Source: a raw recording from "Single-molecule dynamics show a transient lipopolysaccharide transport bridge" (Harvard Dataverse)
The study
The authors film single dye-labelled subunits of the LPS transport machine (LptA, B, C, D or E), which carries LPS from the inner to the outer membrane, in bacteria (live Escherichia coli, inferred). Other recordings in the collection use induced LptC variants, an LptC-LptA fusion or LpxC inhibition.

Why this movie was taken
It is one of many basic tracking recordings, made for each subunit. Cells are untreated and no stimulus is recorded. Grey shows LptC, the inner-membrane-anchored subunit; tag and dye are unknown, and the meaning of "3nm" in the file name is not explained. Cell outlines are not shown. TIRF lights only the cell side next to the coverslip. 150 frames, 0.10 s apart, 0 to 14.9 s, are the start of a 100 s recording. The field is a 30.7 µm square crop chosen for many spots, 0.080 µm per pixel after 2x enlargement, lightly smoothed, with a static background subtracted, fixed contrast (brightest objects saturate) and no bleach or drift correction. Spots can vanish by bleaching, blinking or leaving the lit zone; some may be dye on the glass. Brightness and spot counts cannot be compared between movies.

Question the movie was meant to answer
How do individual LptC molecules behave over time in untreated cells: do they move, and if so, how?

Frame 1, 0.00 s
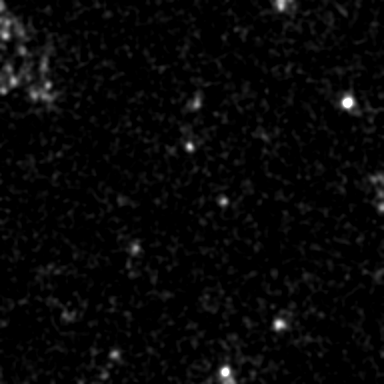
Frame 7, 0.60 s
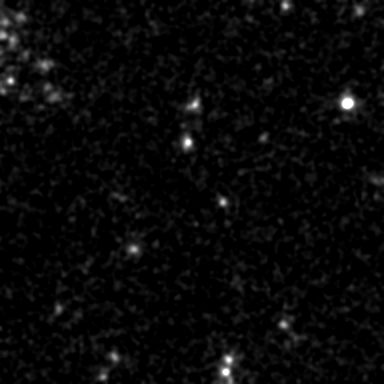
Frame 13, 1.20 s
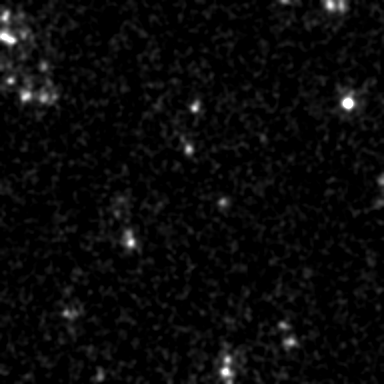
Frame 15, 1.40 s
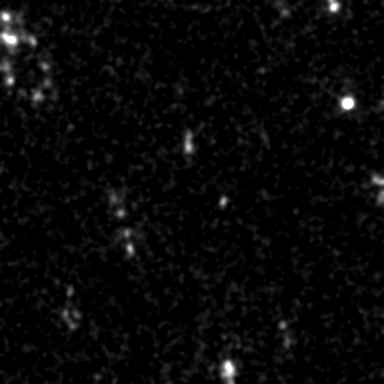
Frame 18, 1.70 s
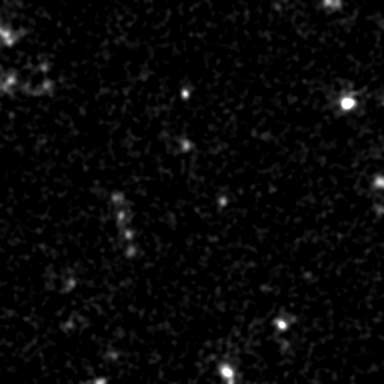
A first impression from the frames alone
LptC light returns to the same places after dark gaps of seconds, in several regions. Seen: separate regions relight within about 0.2-0.4 µm of earlier sites. The lower edge site at left is lit at 0.0, 0.6 and 1.7 s, and again at 7.2-10.6 s in almost the same place, a recurrence the notes only partly recorded. The lower site left of centre is lit at about 1.2-4.6 s and again at 11.5-14.7 s. The upper one is dark around 7.2-8.0 s and then returns. Known: a freely diffusing inner membrane protein would leave such a site within a second. Inference: either one bridged LptC blinks in place for over 10 s, or transport sites outlast individual molecules and are refilled by new copies. The second would mean a durable docking site, perhaps LptD/E in the outer membrane. Dye on the glass and chance overlap in crowded cells are the alternatives.

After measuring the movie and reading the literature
Relit LptC spots: no more than chance here
LptC spots do reappear near earlier positions after seconds of darkness, but in this movie (38 true returns, 39.4 expected by chance) no more often than molecules wandering in a narrow lit strip would, so it gives no evidence for lasting docking sites and cannot exclude a few.

Tests that would settle the claim could not be run: two-colour labelling to see replacement, dye-on-glass blinking, and loss of the bridge. What can be run, recurrence against chance, came out against the claim: 38 true dark-gap returns in this movie versus 39.4 expected.

LptC sits in the inner membrane and joins a protein bridge carrying lipopolysaccharide outward. The first reader saw light return to old places and inferred either one blinking bridged molecule or durable sites refilled by new copies.

Seen: relighting is there. The upper-left site returns 0.03 um from its earlier position, and the lower edge lights seven times, five within about 0.15 um. One listed case fails: the lower-left "site" is a 1.5 um stretch. Three of four gaps checked retain slight light, so some darkness is dimming.

How often should this happen anyway? Lit areas are narrow strips. Of 116 eligible tracks, 47 start near a track that ended at least 1 s earlier; shuffling along the strip gives 46.1. Requiring real darkness, or including the crowded corner, also shows no excess. Site-free simulated diffusion gives 31-49% revisits, against 41%. The premise that a free molecule leaves within a second is not useful, since measured LptC moves about 0.3 um in 1 s.

Against this reading: an isotropic null gave a large excess; pairs at 0.3-1 s exceed the strip null; all four other movies with outlines (3 LptC, 1 LptA) show a weak any-earlier-track excess. With real darkness, 1 of these 4 is significant at 1 s and none at 2 or 4 s. LptC pair excess does not decay steadily with gap. One place in another LptC movie has 6 visits, p=0.013 uncorrected, and the lower edge p=0.08. Immobile LptC tracks show no significant strip-matched excess in four of four LptC movies, with few tracks; immobile LptA does, p=0.035.

Processing could contribute. Static background subtraction, clipping at black and a detection threshold can turn dim light into a dark gap, the 15 s crop hides longer cycles, and the spot-rich field favours overlaps. Projection of a curved cell into one lit strip itself makes revisits look precise.

Untested: cause. Wandering, re-entry, blinking and uneven density are not separated. The conclusion covers this movie; planted recurrence in 18 of 136 tracks was missed, so a minority of true sites could hide. The nearest opened paper, PMC5147803, describes confined TonB and FepA. The source could not be opened. Nothing positive is left as new.

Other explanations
(a) Blinking, dimming or detection loss of one molecule. FOR: excess largest at 0.3-1 s gaps (1.4-1.6x LptC); residual light in 3 of 4 named gaps; such dyes can blink for seconds (PMC7536177). AGAINST: one bright stationary spot never went dark in 15 s; LptC excess did not decay steadily, 1.1-1.3x at 3-6 s but 1.15-1.4x at 6-15 s. A likely contributor, especially below 1 s and for the lower-right pair; about 15% as the main cause.
(b) Uneven density in cells (poles, tilt). FOR: the isotropic excess shrinks once the strip shape is kept. Fits the long-gap excess; about 50% as contributor, not tested by cell coordinates.
(c) Durable sites refilled by new LptC. FOR: lower edge (p=0.08), a 6-visit place in another LptC movie (null maximum 4.38, p=0.013; not corrected for five movies), immobile isotropic excess in one LptC movie (6 vs 1.2 at 0.24 um). AGAINST: strip-matched immobile LptC at >=1 s is 8 vs 6.6, 9 vs 9.2, 6 vs 4.6, 7 vs 4.9, all p>=0.18 (main at >=2 s 8 vs 5.4, p=0.105); small numbers. Immobile LptA 15 vs 11.2, p=0.035. About 5%.
(d) Dye on glass. A dim cell-free spot also gives four separate tracks, so flicker can mimic returns; does not explain moving spots. About 5%.

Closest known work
Nearest opened: PMC5147803 (passages), TonB and FepA single-molecule tracking in live E. coli, confinement radii about 0.27 and 0.18 um, modelled on a curved cell. Same: confined envelope-protein motion keeps spots local. Differs: other proteins; no dark-gap recurrence in passages read. PMC7536177 (passages): multi-second blinking causes false clusters; other dyes. PMC11898776 (passages): cites the source for Lpt bridge detection; studies bulk LPS transport. PMC10842706 (source): not openable. PMC13742822 (opened, abstract-length, no match): LptC-LptH structures. Left as new: only a null measurement for LptC site re-use.

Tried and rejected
Single-rod phase masks: too few isolated cells, none in main. Isotropic jitter null: biased by strip shape. Strict immobile subset: few pairs, loosened in a check. LptD control: too few spots. The any-earlier-track test also counts sites relit recently, so a true dark-gap test was added on re-check. Could not be run: two-colour labelling, fixed-cell or same-dye-on-glass blinking, bridge loss, full 100 s recording, cell outlines for this movie. Searches for LptC site re-use or related work found none. The source was queried before the null tests were finished, but returned nothing.

